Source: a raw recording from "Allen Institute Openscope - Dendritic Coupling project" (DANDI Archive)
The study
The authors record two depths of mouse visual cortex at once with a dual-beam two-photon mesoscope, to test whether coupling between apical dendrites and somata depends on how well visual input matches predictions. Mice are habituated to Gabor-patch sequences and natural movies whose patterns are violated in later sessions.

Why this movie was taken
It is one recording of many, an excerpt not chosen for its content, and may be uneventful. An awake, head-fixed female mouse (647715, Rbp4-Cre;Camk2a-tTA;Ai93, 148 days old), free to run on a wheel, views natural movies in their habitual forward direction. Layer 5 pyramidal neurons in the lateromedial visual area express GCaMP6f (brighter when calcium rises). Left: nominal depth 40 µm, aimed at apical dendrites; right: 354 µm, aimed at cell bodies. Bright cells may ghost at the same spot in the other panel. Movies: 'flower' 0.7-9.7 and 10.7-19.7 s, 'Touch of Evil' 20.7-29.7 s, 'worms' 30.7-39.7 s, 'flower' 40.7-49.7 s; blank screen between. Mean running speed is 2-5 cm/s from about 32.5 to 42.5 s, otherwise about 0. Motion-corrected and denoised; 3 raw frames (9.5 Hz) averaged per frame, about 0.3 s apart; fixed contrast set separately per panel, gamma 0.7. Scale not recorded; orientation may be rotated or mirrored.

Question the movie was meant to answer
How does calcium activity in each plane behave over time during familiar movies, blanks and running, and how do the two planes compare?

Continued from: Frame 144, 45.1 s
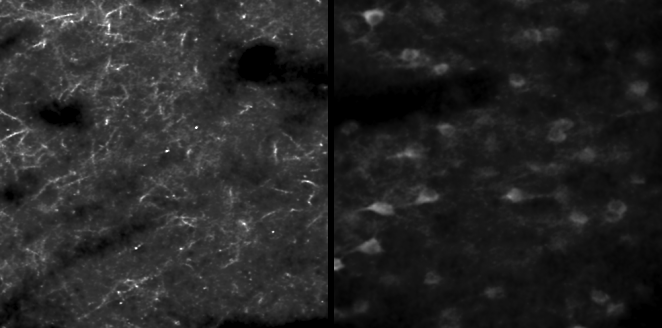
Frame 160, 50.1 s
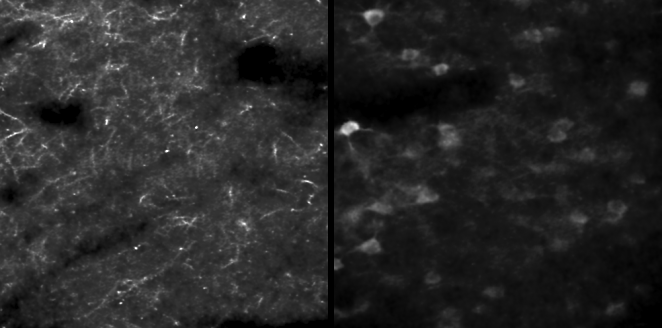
A tuft pattern from the first 'flower' showing reappears at nearly the same moment of this one, and the edge soma active beside it is probably not its parent. From 46.3 s, with the animal still, upper-edge branches flare, and by 46.6 s several scattered segments down to the lower edge have joined; they are near baseline by 47.6 s. Most of these sites flared together at 6.3 s, 5.6 s into the first showing against 5.6-5.9 s now. They are not the branches that fired at 44.4 s. The soma cut by the field edge rebrightens at 45.7, 46.6 and 48.2 s, but it was quiet at 6.3 s, and its strongest burst here, at 48.2 s, comes with only one small tuft patch. Movie-locked drive to a neuron outside the deep plane explains the tuft pattern better. The second showing lacked it, so the response is not fully reliable.

Meanwhile, a blurred cell rises at 47.6 s and a small soma above the vessel bursts at 49.2 s. At 49.8 s, as the blank begins, the blurred cell rebrightens and a few short tuft segments flare, and by 50.1 s the soma below the vessel floods with calcium. The same soma and blurred cell lit after the previous 'flower' offset, near 20.2 s, and in the opening blank, which fits an offset response, though spontaneous firing remains possible.

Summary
Layer 5 neurons join a soma, which integrates local and feedforward input, to an apical tuft that receives much of the feedback. In other work, backpropagating spikes and dendritic calcium spikes link the two; almost all tuft events in V1 also appear in the soma, while about 40% of somatic events fade before the distal tuft [PMC6974354]. Here most somata stayed near baseline while a few at a time burst in sequence, with fast calcium rises and decays of about a second. Clusters came at 2.5-3.5 s, 11.0-12.9 s, 19.5-20.5 s, 24-28 s, 34.4-39 s and 41.6-42.5 s, separated by lulls such as 17.0-18.3 s. Activity occurred during movies and blanks alike.

Tuft branches were mostly steady, with brief flares of scattered segments (1.6, 3.2, 4.4, 6.3, 11.3-12.3, 17.6, 25.5, 27.4 s). Several of the strongest came in the running period (34.7-35.0, 38.1-38.8, 40.0-40.3, 41.6-42.2 s), and others followed at 43.5, 44.4 and 46.6 s with the animal still. Tuft calcium fell by half in about 0.4 s, against 0.5 s in somata, as expected for thin dendrites. The recording began and ended in a blank with some of the same somata active.

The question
Largely for each plane, less for their coupling. Both planes show sparse, brief events, and part of both repeats with the 'flower' movie. The horizontal limb of a hooked tuft branch fired about 1 s into all three showings, with a triangular soma and a process-bearing soma in the following second. Population activity in the three showings correlated in somata (r 0.2-0.35) and tuft (0.2-0.3), but not between different movies (-0.13 to 0.01). The planes coincide only sometimes. Apparent soma-tuft matches at 37.2 and 39.1 s, and at 44.4 and 46.6 s, are weak, because some of the same tuft segments also fired when those somata were quiet (25.5 and 27.4 s; 4.4 and 6.3 s). Most tuft events probably come from neurons whose somata lie outside the deep plane. Strong tuft calcium covered roughly four times more area during running than rest, and somatic activity also rose, but a single bout, overlapping mostly 'worms' and some tissue motion, cannot separate arousal from stimulus. No violations were shown, so prediction effects are untested.

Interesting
1. Tuft patterns recur at matched movie times: 1.6, 11.7 and 41.6 s (about 1 s into 'flower'), 4.4 and 44.4 s (3.7 s in), 6.3 and 46.6 s (5.6-5.9 s in). Tuft dendrites may carry movie-specific signals, inherited from their somata or from feedback. Moderate confidence: three showings, and the last two patterns skipped the second. Test: many repeats, in shuffled order, with soma and tuft of the same traced cell.

2. A somatic ensemble, including the soma below the large vessel, the edge soma and a blurred cell, is active in the opening blank (0.0-0.3 s) and again near 20.2 s, with part of it at 50.1 s. The last two follow 'flower' offset by about 0.5 s. Only one member fired after the first 'flower' offset, and none clearly after 'Touch of Evil' or 'worms'. This could be a 'flower' offset response. Low to moderate confidence, as members also fire during movies. Test: many randomized movie-blank transitions.

3. Scattered tuft segments flare together, while touching or crossing ones stay independent (38.1-38.4 s; the hook's two limbs at 27.4 s). One neuron's tuft may act as a unit, with neighbouring tufts separate. Moderate confidence. Test: sparse labelling, volumetric tracing to the soma and faster imaging.

